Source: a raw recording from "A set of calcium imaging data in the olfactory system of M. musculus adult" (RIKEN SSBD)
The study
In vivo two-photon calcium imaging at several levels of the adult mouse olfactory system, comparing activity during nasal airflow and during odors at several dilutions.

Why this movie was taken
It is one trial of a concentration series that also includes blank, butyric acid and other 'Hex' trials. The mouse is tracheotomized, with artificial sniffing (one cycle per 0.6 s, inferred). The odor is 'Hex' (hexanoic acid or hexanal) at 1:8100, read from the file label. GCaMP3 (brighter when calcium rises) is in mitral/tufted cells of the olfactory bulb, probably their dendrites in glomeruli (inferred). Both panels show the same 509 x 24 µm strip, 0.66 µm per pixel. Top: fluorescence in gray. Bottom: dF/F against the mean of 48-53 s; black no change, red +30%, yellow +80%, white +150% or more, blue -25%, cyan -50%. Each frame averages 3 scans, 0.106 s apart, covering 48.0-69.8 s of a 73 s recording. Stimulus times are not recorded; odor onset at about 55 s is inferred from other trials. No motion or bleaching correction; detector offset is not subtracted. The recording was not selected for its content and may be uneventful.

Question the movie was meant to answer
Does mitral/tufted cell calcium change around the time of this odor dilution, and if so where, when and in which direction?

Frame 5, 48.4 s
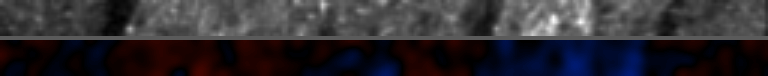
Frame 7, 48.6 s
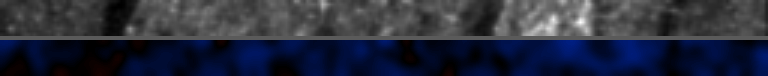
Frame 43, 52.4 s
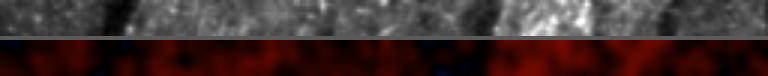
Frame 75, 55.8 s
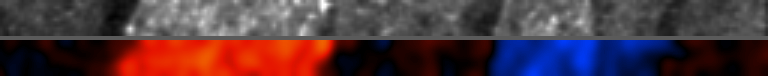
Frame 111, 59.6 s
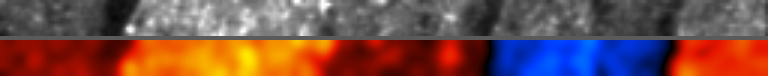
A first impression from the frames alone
The second glomerulus joins a full sniff later. Seen: at 55.4 and 55.8 s the first glomerulus is strongly excited while the second is close to its mean; at 56.0 s the second is abruptly strong. From the notes, the strong rise also waits for the second sniff at 1:2700 and 1:100, so a simple sensitivity threshold is a weak explanation. Inference: early feedforward inhibition, slowly building excitation, or slower odorant access to that part of the epithelium could impose the delay.

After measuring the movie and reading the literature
Second glomerulus starts and stops a sniff late
In three of three single trials of one odor in one mouse, one cluster of smell-relay nerve endings lit up on the first artificial sniff, while another about 0.3 mm away responded strongly only on the second sniff and gave one more full response after the first had stopped.

Mitral/tufted cells pass on what a glomerulus receives, sniff by sniff. Here two glomeruli in one strip are excited by the same odor; does the far one (G2) truly join a sniff after the first (G1)?

Untested first: there is one trial per dilution, one mouse and one pair, and no axon imaging, inhibition block, changed sniff period or flow trace, so only timing is shown, not cause.

The timing holds in 3 of 3 Hex trials. At 1:8100 G1 passes +30% at frame 70 and G2 at frame 76, 0.64 s later, against a 0.60 s sniff; G2's mean in the first odor sniff is -1%, in the second +50%. At half of its own plateau every G2 sub-band follows every G1 sub-band, by 3-6 frames across the trials. At 1:100 a weak first-sniff G2 response exists, so only the strong response waits. The blank shows no such response. Averaging three scans could blur onset by about a frame, not create this gap.

A second fact was not in the original note. When G1 stops, G2 gives one more full-size sniff response in 3 of 3, then decays over two or more sniffs. A less sensitive glomerulus should start late and stop early, so a threshold alone fits poorly, as the first reader suspected. The caveat is that delivered concentration was never measured and the series appears to run downward. The half-fall lag, 0.89-1.07 s, exceeds the onset lag, so this is not an exact shift.

The far-end region is probably not intrinsically slow: butyric acid drives it past +100% within about half a second, but that strip aligns poorly at this end. Nor is G2 a smeared signal, since it keeps strong sniff modulation and peaks slightly before G1.

My best explanation (about 55%, inferred) is excitatory drive that loads over the first sniffs and clears slowly, helped by a partly filled first sniff. At 1:100 two weaker regions behave likewise. Published imaging finds across-sniff dynamics mostly in the input, with hexanoic acid an example of slow facilitation (PMC8059884). Against it, the lag hardly shortens with concentration, and G2's first peak after G1 stops exceeds its plateau in 3 of 3, which favours release from inhibition (about 25%). That rival in turn lacks a clear first-sniff dip, and part of the suppression and rebound is in the blank.

The original paper could not be read; its Figure 6 or S6 may plot these traces. Glomerulus-specific recruitment over several sniffs is known. What is left is a paired late start and late stop, not found in the passages read: a clean example of a known kind.

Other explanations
1. Feedforward or lateral inhibition gates G2 in the first sniff, about 25%. FOR: neighbouring regions fall in that sniff (-18%, -15%); G2's largest late peak comes as G1 stops, in 3 of 3. AGAINST: no clear G2 dip in the first sniff; G1 is even more active later while G2 fires; part of the suppression and offset rebound is in the blank (-10% and about +7%); Moran et al. report little evidence for inhibition-driven suppression. Needed test, not possible here: GABA block.
2. Sensitivity threshold with a weak first odor sniff, about 15% as sole cause. FOR: odor lands part-way through a sniff; G1's first sniff is only 54-62% of its second; at 1:100 G2 responds weakly in sniff 1. AGAINST: on a linear scale the first sniff of 1:100 would have to carry about 1/80 of the odor; a less sensitive glomerulus should switch off first, but G2 switches off last. Caveat: delivered concentration unmeasured; file order suggests a descending series, and line carryover could compress the range.
3. Two chemicals arriving at different times (impurity or stickier component), about 5%; untested.
4. Display, averaging, motion or indicator artefact, under 2%.

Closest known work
NEAREST: PMC8059884 (Moran et al. 2021), opened. Same: under artificial inhalation, successive inhalations give facilitating, adapting or suppressive glutamate and calcium dynamics that differ between glomeruli for one odor; slow facilitation exemplified by hexanoic acid; concentration can recruit signals with repeated inhalations. Left as new: the paired late start and late stop of one glomerulus against a neighbour over a nominal 81-fold range, not found in the passages read (I did not read the whole paper).
PMC6397951 (Homma et al. 2019), opened at passages: glomerulus-specific onset latencies over about 150 ms in juxtaglomerular cells; some signals needed two or more inhalations to peak. Differs in cell type and time scale.
PMC8578712 (2021), opened at passages: blocking postsynaptic excitation or GABA-B hardly changed inhalation-linked glutamate dynamics.
PMC3610170, opened at passages: responses predicted by summing sniff-triggered responses with sniff-number weights.
PMC7378796, opened at passages: sniff-locking.
PMC6597857 and PMC6397952: seen in search only, not opened.

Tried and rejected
Motion, repeated frames, saturation: rejected. A fixed threshold favouring the brighter G1: rejected, since the gap survives at half of own plateau in all sub-bands. Slow indicator or low-pass kinetics in G2: rejected, full sniff modulation retained. Late within-sniff phase of G2: rejected, G2 leads. Far-end region unable to respond in a first sniff: argued against by butyric acid, with poor local registration. Exact one-sniff shift: not upheld; smoothed-envelope best shifts are 0.42-0.46 s at onset and 0.82-1.20 s at offset (onset value shortened by the 0.6 s averaging). A check failed on a syntax error and was rerun as a check.

